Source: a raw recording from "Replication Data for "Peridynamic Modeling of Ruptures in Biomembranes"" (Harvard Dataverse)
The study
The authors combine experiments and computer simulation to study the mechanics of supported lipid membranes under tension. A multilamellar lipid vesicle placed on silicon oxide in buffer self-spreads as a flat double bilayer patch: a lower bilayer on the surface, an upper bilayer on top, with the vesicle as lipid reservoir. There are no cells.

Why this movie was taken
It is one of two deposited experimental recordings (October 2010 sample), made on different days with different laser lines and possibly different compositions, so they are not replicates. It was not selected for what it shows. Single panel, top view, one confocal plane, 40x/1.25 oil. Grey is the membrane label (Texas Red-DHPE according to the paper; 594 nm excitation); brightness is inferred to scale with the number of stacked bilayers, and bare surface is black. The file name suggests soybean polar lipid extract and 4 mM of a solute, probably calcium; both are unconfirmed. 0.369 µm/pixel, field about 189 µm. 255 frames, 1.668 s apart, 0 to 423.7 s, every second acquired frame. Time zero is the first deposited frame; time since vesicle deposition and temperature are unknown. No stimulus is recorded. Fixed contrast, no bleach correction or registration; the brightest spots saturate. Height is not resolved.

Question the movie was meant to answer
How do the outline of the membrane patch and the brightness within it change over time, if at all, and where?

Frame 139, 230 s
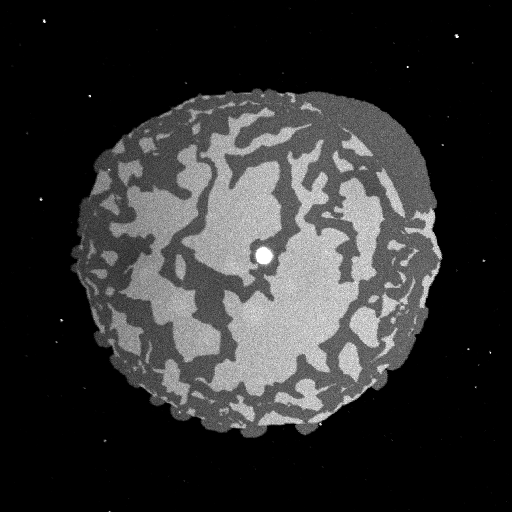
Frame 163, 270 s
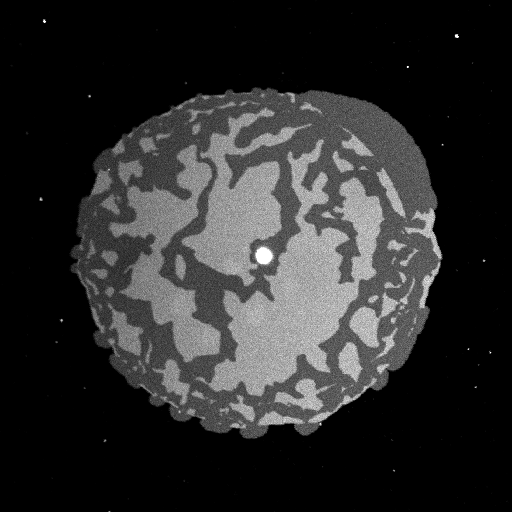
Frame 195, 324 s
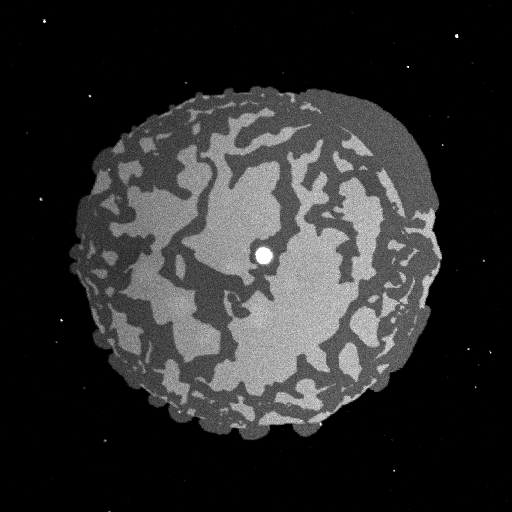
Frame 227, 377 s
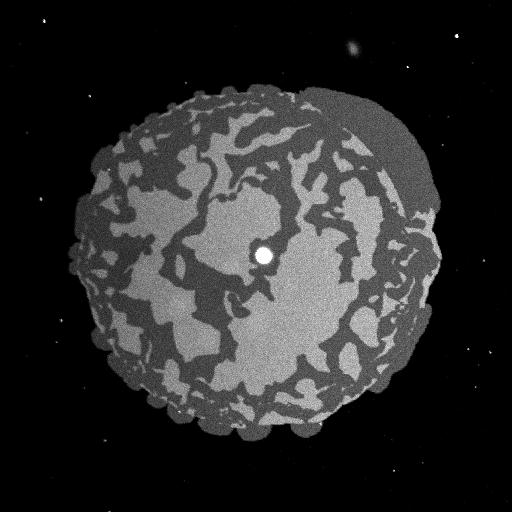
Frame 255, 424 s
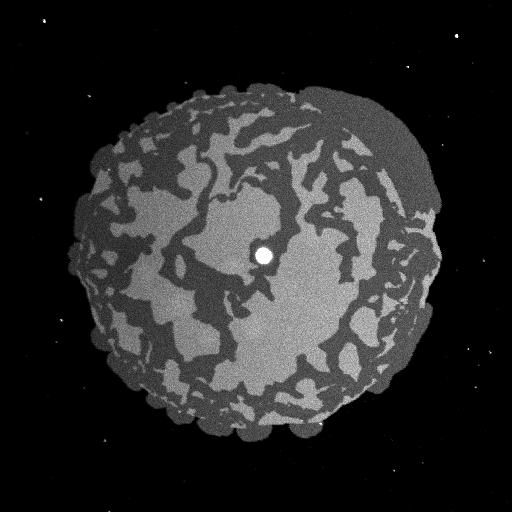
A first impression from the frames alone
Tears deep inside the patch are followed within about 2 s by faster spreading all around the outline. Frames show islands surrounded by single bilayer tearing at 320-322, 335-339 and 354-357 s. The notes measured 39-65 µm² of growth in 7 s after the larger tears, against about 13 µm² in quiet stretches, as small gains at many bulges. Freed upper-bilayer lipid has no fold to roll around nearby, so inference is that it enters the lower bilayer at the island edge or at fused contacts and relaxes its tension over the whole patch. The background describes exchange only around the outer fold. A second route between the stacked bilayers, with fast long-range tension transmission through a supported membrane, would be new for this system.

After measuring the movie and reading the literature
Inner membrane tears push the distant edge outward
In one membrane patch, at each of four tears in cut-off islands of the upper membrane, the outer edge gained extra area equal to about 60 to 80% of the torn area within a few seconds; how the lipid gets there was not seen.

The patch is two stacked bilayers. After the first ruptures the upper one is broken into islands on a continuous lower bilayer, and some islands tear again late in the movie. What could not be tested comes first: no lipid was followed, tension was not measured, and all four events come from one patch, two of them from one island. The other movie has no such tears.

What is seen is firm. At 4 of 4 island tears (frames 128, 194, 203, 214) the outline gains 22.6, 25.0, 16.6 and 55.2 µm² above its steady growth, where quiet windows never exceed 4.5. These are 62-80% of the torn areas. Growth before the tear frame stays within noise in 4 of 4.

Could the processing make it? The analysis uses an 8-bit single plane and every second acquired frame. Thresholds from 0.35 to 0.65 agree, shift is at most 0.04 px, and intensity was normalised. Sampling does limit the order within 1.67 s, and the baseline choice changes the step: a steeper one gave 15.6, 10.7 and 50.5 µm² for the reader's three tears.

The claim of growth all around needs narrowing. All distance quarters respond clearly in 2 of 4 events (194, 214). At 203 the far quarters are weak, and at 128, where the tear is only 7-9 µm from the rim, the farthest does not respond. No distance delay is resolved.

The proposed route is supported but not shown. Torn islands make no visible double-bilayer contact with the rim in 4 of 4, by a test that does find contact for two rim tears. Extra growth is mostly at single-bilayer edge, though edge near double bilayer also rises at 214. However, injected threads with less than about 0.2 µm of membrane width escape detection, so thin tubes to the outer fold remain a rival. Part of the torn area, 20-40%, is unaccounted for. Three small changes gave mixed responses, and one fast frame, 56, has no visible tear.

The source paper, the nearest I opened, already says ruptured lipid migrates to the edges onto the substrate and that patches keep spreading. What is left as new is the timed, area-matched step for islands cut off from the edge. A 2026 paper proposes upper-to-lower migration under cooling. Two earlier rupture papers were not opened. I judge this a real new case of a known transfer, with its path still unproved.

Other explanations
1. Lipid reaches the outer fold through threads too thin to see (about 17%). For: the paper describes threads at pinned sites; injected threads under about 0.2 µm membrane width are missed; rim-touching tears have a similar ratio. Against: extra growth is mostly at single-bilayer edges, and spread round the rim in 2 of 4 events.

2. Reverse or common cause: the outline moves, or the patch is disturbed, and this tears the island (about 8%). For: order inside one frame is unresolved. Against: no pre-tear growth in 4 of 4, growth one frame after the tear at 203, near-side bias in 3 of 4.

3. The vesicle releases lipid at the same moments (about 3%). Against: scaling with torn area and near-side bias of the left-hand tear at 128. Vesicle content was not measured (saturated).

4. Focus, drift, bleaching, threshold or file-sampling artefact (about 2%). Against: thresholds agree, shift at most 0.04 px, brightness normalised per frame.

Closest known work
Nearest opened: PMC5102442 (source). Same: lipid from upper-bilayer ruptures goes to the edges onto the substrate, and patches keep spreading. Left as new: the step for islands with no visible contact with the edge, its area ratio, its timing, and its weakening with distance in some events.

PMC13217610 (opened at passages only): proposes lipid migration from the upper lamella of bilamellar regions into adhered unilamellar regions on glass. Same idea of exchange between layers; differs in being driven by a cooling transition, with no tears and no advancing outline.

PMC4584287 (opened at passages only): patterned stacked bilayers; the passages report no area transfer between layers after tearing.

Not opened (not in the search): refs 1 and 2 of the source (Gözen 2010 fractal ruptures; Gözen 2013 pore repair). Either may describe part of this.

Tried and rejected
Whole-patch double-bilayer area is too noisy per frame (residual sd about 6 µm²). Its windowed fall around the reader's three tears, 55.5, 43.1 and 88.1 µm², exceeds torn area because it includes slow loss. The first step estimates with a steeper assumed baseline were lower (15.6, 10.7, 50.5 µm²); the value depends on the baseline.

Small changes of 3-4 µm² do not extend the dose-response: outline growth fell slightly after frames 59 (36.4 to 32.4) and 118 (26.4 to 24.6) and rose after 164 (23.1 to 28.6). One fast frame, 56 (9.8 µm²), has no visible tear. The fitted onset for the 194 tear is slightly early (192.75), but per-frame growth before it is within noise. A bright particle moved over the left island before and after the 128 tear; a role in that one event is not excluded. A distance delay was sought and not found.

